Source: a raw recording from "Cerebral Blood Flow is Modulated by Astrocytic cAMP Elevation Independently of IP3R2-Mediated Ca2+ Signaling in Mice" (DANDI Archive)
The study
Astrocytes wrap the brain's blood vessels. The authors ask whether raising cAMP in mouse cortical astrocytes changes vessel diameter, and whether that needs calcium release through the IP3 receptor type 2. bPAC, a bacterial enzyme that makes cAMP under blue light, is expressed in astrocytes by AAV.

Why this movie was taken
It is one of several recordings of bPAC mice given a 25 ms blue-light pulse; the collection also holds calcium and blood-plasma imaging, IP3R2 knockouts, and startle and whisker stimulation. Here a male C57BL/6j mouse, 11 weeks, under ketamine-xylazine, is filmed over somatosensory cortex with a one-photon macroscope. Left: fluorescence of Pink Flamindo in astrocytes (brighter when cAMP rises); vessels are dark, single cells not resolved. Right: smoothed brightness change from the first 18 s (mid-grey none, white brighter, black dimmer; range ±13.7%). Blood volume, movement and bleaching also alter brightness; neither motion nor bleaching is corrected. The excerpt covers 119.2 s in 150 frames, 0.8 s apart, each averaging 4 raw frames. The pulse is expected at about 19 s, but its time is not stored in the file. Scale not recorded; the view may be rotated or mirrored.

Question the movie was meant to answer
Does the astrocytic cAMP indicator signal change across the cortex after a brief blue-light pulse and, if so, when, where, in which direction and for how long?

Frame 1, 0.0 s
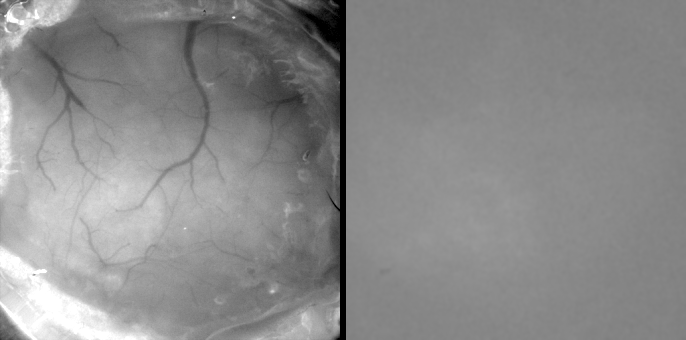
Cortical astrocytes here sit at resting cAMP, before the expected pulse. The change map is almost uniformly mid-grey, and its faintly lighter patch over the brighter central cortex could be slow bleaching or a small blood-volume fluctuation as easily as cAMP.

Astrocytes tile the cortex and wrap its vessels with endfeet, placing them between neurons and the smooth muscle and pericytes that set vessel diameter. Normally noradrenaline and other transmitters acting on Gs-coupled receptors raise astrocytic cAMP through adenylyl cyclase, and phosphodiesterases remove it. Ketamine-xylazine probably keeps that drive low, since xylazine suppresses noradrenaline release. bPAC bypasses the receptors: blue light switches on its cyclase, which should keep making cAMP for some seconds after a 25 ms flash, until the enzyme relaxes in the dark. Pink Flamindo should then brighten wherever astrocytes carry both proteins.

Branching surface vessels stand out as dark trees because haemoglobin absorbs light and blood carries no indicator. Between them, the astrocytes' pooled fluorescence forms a continuous glow, strongest in the central-lower cortex, which may reflect expression or uneven illumination. The same absorption complicates the test: if vessels dilate, extra blood would dim the tissue and could mask a cAMP rise.

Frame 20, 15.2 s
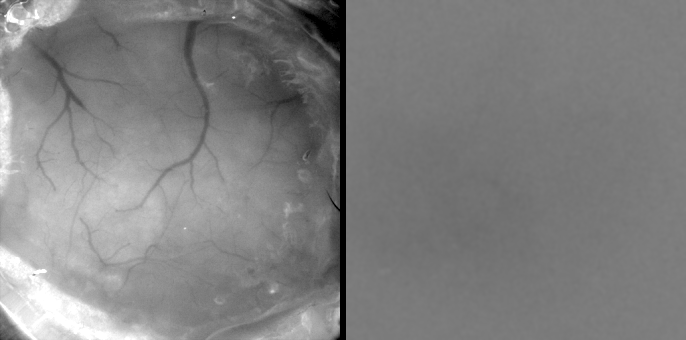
Astrocytes show no cAMP rise before the expected pulse. Instead, their Pink Flamindo signal falls slowly and steadily by a few percent at most, passing from slightly above the baseline average to slightly below it at about 8 s. The loss is greatest over the bright central-lower cortex, the same patch that looked lighter at the start. This steady drift makes bleaching more likely than the brief blood-volume fluctuation I also considered: indicator molecules are probably being destroyed fastest where excitation is strongest or where indicator supplies most of the light. A slow rise in blood volume or a fall in resting cAMP could add to it, though the surface vessels show no obvious widening.

The lack of brightening also suggests that the imaging light is not progressively activating bPAC, although bleaching could hide a small rise. A response to the pulse should therefore break this downward trend, and a later return to dimming need not mean that cAMP has fallen below rest.

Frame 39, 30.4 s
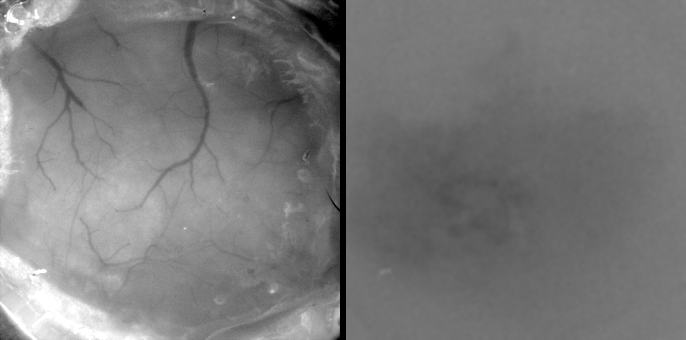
Astrocytes probably respond to the expected pulse here with a small, brief cAMP rise. From about 20 s their Pink Flamindo signal stops falling across the cortex and holds against the earlier downward trend until it peaks near 24 s. Upper cortex, where the drift is weak, actually brightens by about 0.3-0.4% between 18 and 23 s. In the central cortex, where the drift had been steepest, the same rise appears only as a plateau, roughly 0.4-0.9% above the trend depending on how that trend is drawn. It is largest around the end of the central vessel's lower branch. The bone margin shows no matching upturn at 24 s, so a brighter lamp is an unlikely cause.

The timing suits bPAC, which in other cells keeps making cAMP with a decay time of about 10 s after a flash [PMC8522238]. Blue light can also brighten mApple-type indicators directly, but in R-GECO1 that effect fades within about a second [PMC3586699], whereas this rise builds for 4-5 s. Less blood could mimic it, although surface vessel widths do not measurably change.

Dimming resumes after about 24 s at nearly its former rate, reaching about 4% below baseline in the darkest central-left cortex at 30 s. It continues the pre-pulse decline, so bleaching still explains it better than a dilation set off by the pulse.

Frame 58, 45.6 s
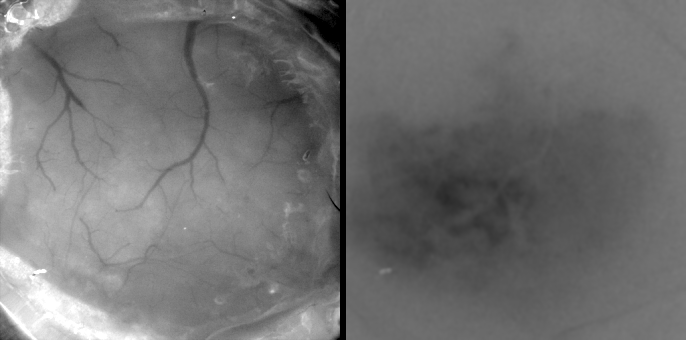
Astrocytes let the small cAMP-indicator rise fade over this interval: the signal sinks back onto its downward trend by about 40-42 s, roughly 20 s after the expected pulse. That course would fit bPAC relaxing in the dark while phosphodiesterases clear the cAMP. Beneath it the dimming deepens without a rebound, reaching roughly 7-8% below baseline in central-left cortex, with smaller losses across a broad surrounding area. Spontaneous vasomotion is an unlikely cause of this decline, because its cycles usually last about 10 s in other recordings.

The dark patches lie in tissue between vessels, while the central vessel's lower course and a fine branch emerge as paler lines from about 38 s. These vessels are dimming less than the tissue, not necessarily brightening, as expected if indicator is lost from astrocytes while blood contains none. This argues against marked dilation of these surface vessels; the lower branch even looks slightly narrower, though loss of glow from the tissue beside it could produce that.

Capillaries and penetrating arterioles holding more blood could still add to the dimming. Acidification, if it affects the indicator, could also contribute; brightness alone cannot separate these from bleaching.

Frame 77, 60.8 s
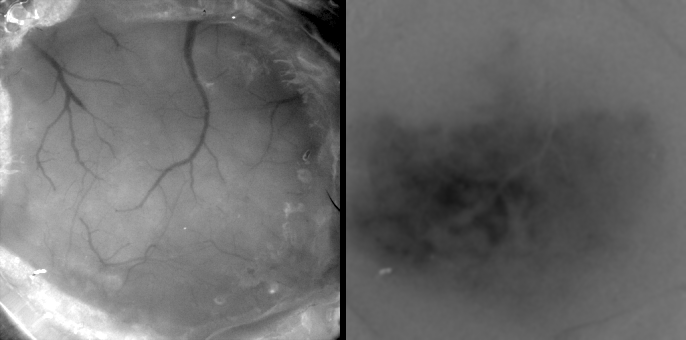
Astrocytes show no second cAMP-indicator rise up to about 42 s after the expected pulse. Their signal keeps falling, to roughly 10% below baseline in central-left cortex, but more slowly than over the previous 15 s.

The outer limits of the dimming stay put: the upper border barely moves, and it was already faintly drawn by the pre-pulse decline, so the pulse did not create it. Inside that outline the loss does shift. The tissue near the end of the central vessel's lower branch, among the fastest to fade before the pulse, is now fading at about a third of that rate, while tissue farther left loses signal as fast as the darkest patches. Bleaching would do this if the most strongly excited indicator ran down first and less exposed or deeper indicator followed; a wave of activity or blood is less likely, because nothing recovers behind it. The central vessel and its branches remain paler than their surroundings.

A lasting blood-volume increase remains possible, but no surface vessel visibly widens. bPAC activity should by now have largely faded, so little further cAMP production is expected; a fall in cAMP below rest cannot be excluded.

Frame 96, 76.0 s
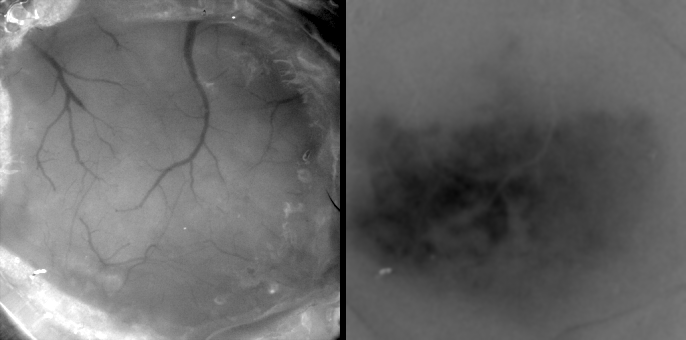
Astrocytes show no new cAMP-indicator rise about 57 s after the expected pulse, and their signal has fallen only slightly further, to roughly 11-12% below baseline in the darkest central-left tissue. The loss is now faster farther left than in those darkest patches. It is also not quite steady: it nearly stalls around 66-69 s, deepens by about 74 s, then levels off. Similar, smaller steps appear over the bone margin, so part of this unevenness is probably a field-wide change in light; small blood-volume changes may supply the rest.

The affected tissue keeps its outline, with a nearly straight upper border that crosses the central vessel instead of following its branches. A single vessel's supply territory is therefore an unlikely cause. The same border marked the decline before the expected pulse, and resting fluorescence steps up across it, so it more likely marks where indicator is plentiful or strongly lit than where astrocytes answered the pulse. The surface vessels show no visible widening and remain paler than the surrounding tissue in the change map.

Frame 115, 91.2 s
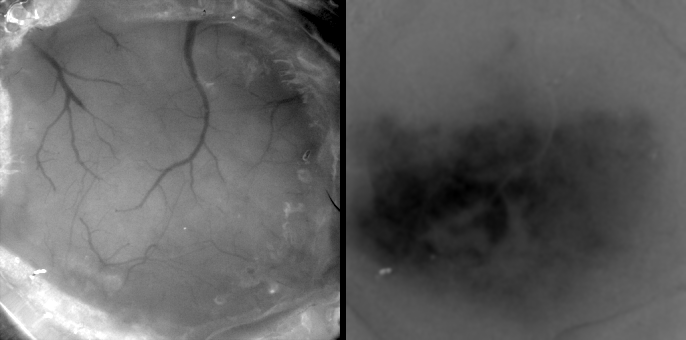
Astrocytes show no further cAMP-indicator rise about 72 s after the expected pulse. Their signal slips a little more, to roughly 13% below baseline in the darkest central-left tissue, with no rebound. Over the past minute the decline there has slowed, as bleaching would if a vulnerable pool of indicator were running down. Tissue farther left, which lagged at first, still loses signal faster and is catching up.

The small rise after the expected pulse ended long ago, and in other cells bPAC's cyclase activity decays within tens of seconds after light [PMC8522238]. A transient dilation would be expected to reverse by now and let the tissue brighten, and this is not visible. This favours lasting indicator loss, without excluding slow vascular recovery or a prolonged fall in cAMP.

Upper cortex and the bone margin have also dimmed, by roughly 3-4%. Part of the loss is therefore probably general, from bleaching, scattered light or lamp drift, with a larger regional loss added within the unchanged outline.

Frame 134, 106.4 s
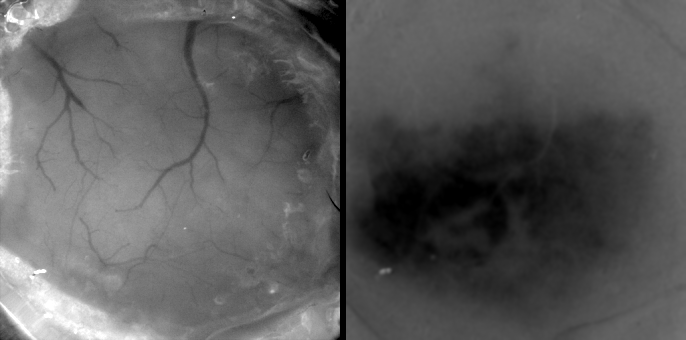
Astrocytes show no further cAMP-indicator rise about 87 s after the expected pulse. Their signal drops by another 1-1.5%, mostly between about 94 and 104 s after a brief near-stall. The darkest central-left tissue is now about 14% below baseline, at the limit of the change map, so further loss there no longer shows in it. The loss is faster in the tissue farther left and on the opposite side of the central vessel, which had lagged behind.

This renewed fall need not mean that bleaching has sped up. Upper cortex slips to about 4.5% below baseline and the bone margin dims in the same step, so part of it is field-wide, from light or a general change; a small blood-volume change in the cortex may add to it. No surface vessel visibly widens.

Pink Flamindo is built from mApple [PMC5544736], which in other work loses fluorescence under illumination and slowly regains it in darkness [PMC3586699]. Some of the "bleaching" may therefore be recoverable rather than destroyed indicator, but under continuous imaging the two would look alike.

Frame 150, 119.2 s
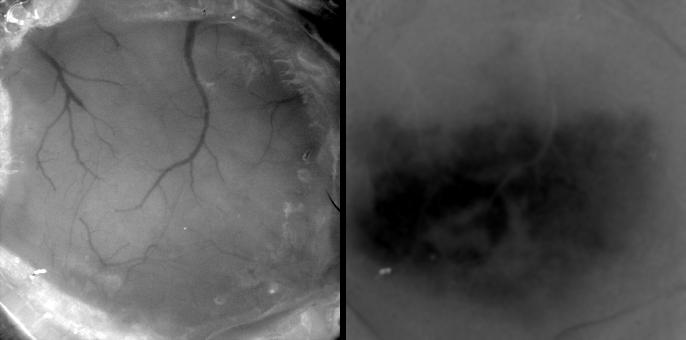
Astrocytes end the recording, about 100 s after the expected pulse, with no cAMP-indicator rise beyond the small one that followed it. Over this interval the loss almost stops: central-left tissue and the tissue across the central vessel lose less than about 0.5%, and the darkest patches sit at the map's floor, about 14% below baseline. Upper cortex does not dim further; it brightens by about 0.5% near 109 s, then slips back. That step is much weaker over bone, so a brief fall in cortical blood volume is possible. The central vessel stays paler than its surroundings in the map, and no surface vessel visibly widens.

The pale island near the end of the central vessel's lower branch has lost only about 10%, although before the pulse it faded as fast as the tissue that is now darkest. Stable background glow would have slowed it from the start, so its bleachable pool probably ran down sooner, leaving more stable fluorescence behind.

The decline began before the pulse and never reversed, so indicator loss remains the likeliest main cause, perhaps with added blood absorption. How much of the earlier brief rise was cAMP cannot be settled without a no-pulse recording and a separate blood-volume measurement.

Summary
Cortical astrocytes contact vessels through endfeet. Blue light should make bPAC produce cAMP inside them, brightening Pink Flamindo, while haemoglobin in any extra blood would dim the same tissue.

Astrocytes probably did raise cAMP, briefly and slightly. Their signal was already falling before the expected pulse near 19 s. From about 20 s the fall stopped, the signal peaked near 24 s at roughly 0.4-0.9% above its trend in central cortex, and it was back on the trend by about 41 s. Upper cortex brightened outright by 0.3-0.4%; bone beside the window showed no upturn at the peak. Another recording of the same mouse and three from other bPAC mice show a clearer rise at the same time.

Beneath this ran a larger decline, about 4% below baseline in the darkest central-left cortex at 30 s, 10% at 61 s, 13% at 91 s and 14%, the map's floor, by 106 s. Upper cortex lost about 4.5%. The outer border stayed fixed, but the fastest loss moved from the centre to tissue farther left and then also to the opposite side of the central vessel. Surface vessels did not measurably widen.

Progressive indicator loss, by bleaching or entry into dark states, is the likeliest cause of the decline, perhaps with some added blood absorption.

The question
Yes, probably: the indicator signal rises transiently after the expected pulse, from about 20 to 41 s, across the cortex and most strongly in its lower central part. The 30.4 s frame follows the peak, and the map hides the rise because bleaching cancels it. The lasting dimming is not the response: it was already visible at 15.2 s, before the pulse, and its outline was too.

The movie answers only partly. The pulse time is not stored, and bleaching, blood absorption and movement are uncorrected, although measured drift is negligible. Direct photoactivation of an mApple-type indicator is a concern, but in R-GECO1 it fades within about a second [PMC3586699], and cells with Pink Flamindo alone barely brightened in blue light [PMC5544736]. A brief fall in blood volume remains possible. The movie neither supports nor refutes cAMP-driven dilation.

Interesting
1. The dimming region keeps a nearly straight upper border that crosses the central vessel. It was present before the pulse and coincides with a step in resting fluorescence, so astrocytes there may share viral expression or light exposure rather than a blood supply. I am fairly confident of the border, unsure of its cause. Histology for both proteins, a map of illumination and a no-pulse recording would separate these.

2. Tissue near the end of the central vessel's lower branch was among the fastest to fade at first, then slowed early and ended paler than its surroundings. Its bleachable indicator probably ran down sooner. The brief rise was also largest around here, perhaps because more of the light there comes from indicator. Confidence in the cause is moderate. Repeating at lower excitation power, with a cAMP-insensitive indicator, would test it.

3. A faint dark streak in upper cortex beside the central vessel is present before the pulse and lasts to the end, about 0.6% darker than its flanks at 30.4 s and 0.9% from 60.8 s onward. Its persistence suits a strip of tissue with more bleachable indicator better than a temporary rise in blood volume. Confidence is low. Simultaneous haemoglobin reflectance or plasma imaging would test it.

